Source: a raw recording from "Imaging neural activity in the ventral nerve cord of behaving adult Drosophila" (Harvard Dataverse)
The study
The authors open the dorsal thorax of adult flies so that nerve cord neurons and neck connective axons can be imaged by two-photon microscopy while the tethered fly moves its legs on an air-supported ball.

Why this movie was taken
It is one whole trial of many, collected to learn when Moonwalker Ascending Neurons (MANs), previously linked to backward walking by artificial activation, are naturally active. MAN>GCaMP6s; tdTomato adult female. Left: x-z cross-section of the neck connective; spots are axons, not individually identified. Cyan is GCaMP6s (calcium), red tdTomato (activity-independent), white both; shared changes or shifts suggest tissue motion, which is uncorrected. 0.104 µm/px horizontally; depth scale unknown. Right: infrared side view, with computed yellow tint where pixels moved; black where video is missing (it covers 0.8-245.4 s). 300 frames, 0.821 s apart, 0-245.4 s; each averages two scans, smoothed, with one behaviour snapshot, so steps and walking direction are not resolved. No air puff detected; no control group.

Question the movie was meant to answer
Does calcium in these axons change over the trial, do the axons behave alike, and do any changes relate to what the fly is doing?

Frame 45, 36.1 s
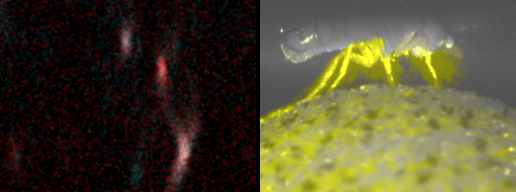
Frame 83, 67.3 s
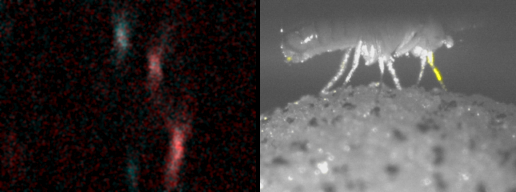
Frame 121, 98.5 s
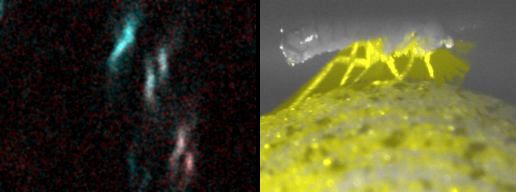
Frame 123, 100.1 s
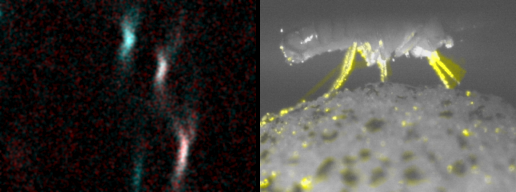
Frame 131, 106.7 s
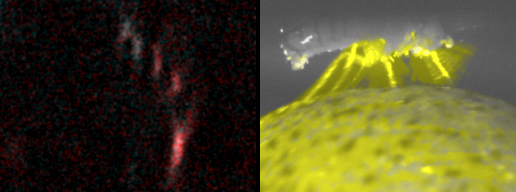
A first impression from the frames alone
Upper-pair bursts tend to begin at a hitch inside a walking bout, not at its onset. Seen: at these times the legs sweep less, the abdomen often moves and the ball often slows; within about one or two frames GCaMP6s jumps against tdTomato in both upper axons and stays high for seconds. Onsets at 106.7, 170.7 and 245.4 s bring no immediate rise. Inference: the pair may report a change of leg action, such as pushing at the ball, bracing or reversing. Not every burst shows a hitch (71-74 s does not clearly), and the hitches were picked out after the bursts were known.

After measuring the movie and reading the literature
Moonwalker axon bursts accompany brief mid-walk leg pauses
In this fly, 10 of 15 bursts in two nerve fibres thought to run from nerve cord to brain came at a brief pause in leg sweeping during walking and only 1 of 19 walking starts had one, which fits, but does not itself prove, the push-down link the authors already published.

Moonwalker ascending neurons run from the fly's nerve cord to its brain. The first reader noticed that the upper two axons brighten when walking is interrupted, not when it starts. What would prove the cause, a push on the ball, could not be shown here. The ball's edge seemed lower at pauses, but the difference vanished in all four movies once frames were matched for motion tint.

The timing is real in this movie. An automatic detector found 15 bursts and recovered all seven listed times. The two axons move together (r=0.94). I picked leg pauses from the behaviour panel alone: 10 of 15 bursts fall within one frame of one, against 5.35 expected when bursts are shifted within walking (p=0.008). Half of the 20 pauses have no burst. Only 1 of 19 walking starts has a burst nearby. The quoted start at 245.4 s is the last frame and cannot be judged.

Across flies it holds less well. It repeats in fly3 (15 of 26 bursts) and, on few pauses, in fly1 (3 of 11). It does not repeat in fly4 (5 of 27, chance level), where 7 of 14 walking starts do have a burst. Some measures went against it in the main movie too: ball slowing and leg dip around bursts were no greater than at random walking moments.

Averaging two scans doubles the spots when tissue shifts, and can lower red for a frame. It is unlikely to make the bursts: two to three frames after a pause green was up 0.74 and red 0.10. The 0.82 s frames do hide steps, ball direction and the order of calcium and movement.

The likeliest account is already printed. The authors report that dorsal MAN events go with fore-aft ball rotations made when flies extend all six legs and push down. A later screen reports MAN encoding of pushing and backward walking, and says forward walking often co-occurs with pushing. At several pauses here the legs look straight, by eye only.

What is left is small. In this fly a burst came at 10 of 10 pauses with abdomen movement and 0 of 10 without. That split was made after seeing the traces, is weak in fly1 and absent in fly3 and fly4. A hard push may simply move the abdomen in flies whose abdomen is free to move. Full-rate video with ball rotation, scored blind, would separate pushing, reversing and ordinary pausing. Whether the axons command, copy or sense the act is untested; the authors leave the order open as well.

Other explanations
1. Reversal or backward walking. For: MANs are reported to encode backward walking as well as pushing. Against: nothing here, since ball direction is not resolved. About 15% as main driver; may co-occur.
2. Abdomen movement, or a bracing act that includes it, is what matters. For: 10 of 10 vs 0 of 10 pauses in main, weaker in fly1. Against: absent in fly3 and fly4. About 15%; overlaps with pushing.
3. Stop or arrest signal. For: walking often ends soon after. Against: in main 79% of bursts vs 72% of walking frames, and fly3 bursts without stopping. About 8%.
4. Any leg slowing, or time in bout. Against: time-matched excess in main and 0 of 10 pauses without abdomen movement. For: leg dip alone tracks rises in fly3 and fly4 (r -0.34, -0.49). About 7%.
5. Tissue motion. For: spots double and red drops in single frames. Against: two to three frames later green is up 0.74 and red only 0.10 in main, 0.62 vs 0.03 in fly1, 0.19 vs 0.04 in fly3. About 3%.

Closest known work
Nearest: PMC6197219 (opened; source paper): same neurons and dataset, bursts with six-leg push-downs. Left over: placement mid-bout and the abdomen split, neither found in the passages read. PMC10076225 (opened, passages): MANs show prominent encoding of pushing and backward walking, weaker forward walking, which 'often co-occurs with pushing'; this nearly gives the mid-walk placement. PMC11446846 (opened, passages): different ascending neurons (BRK) correlate with ball-pushing or grooming in a subset of halts. PMC9411199 (opened, passages): neck connective imaging, no MAN pushing result in those passages.

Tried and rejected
Ball lowering as evidence of pushing: rejected, it disappears when frames are matched for motion tint, so checks do not count for it. Burst-triggered leg dip in main: no effect (p=0.73); its two-frame window does not require walking to resume, which may be why it differs from the blind pauses. Ball slowing: not specific in main (p=0.98). Frame-level abdomen counts (12 of 13 vs 0 of 18) replaced by pause-level counts because neighbouring frames are not independent. Stop prediction: near base rate. Ventral spot as silent control: only partial, it rises 0.13 in main, 0.32 in fly1, and is noisy in fly4. Fly4 as a repeat: withdrawn. Tests needed but not possible here: ball direction, full-rate video, blind scoring of leg extension.

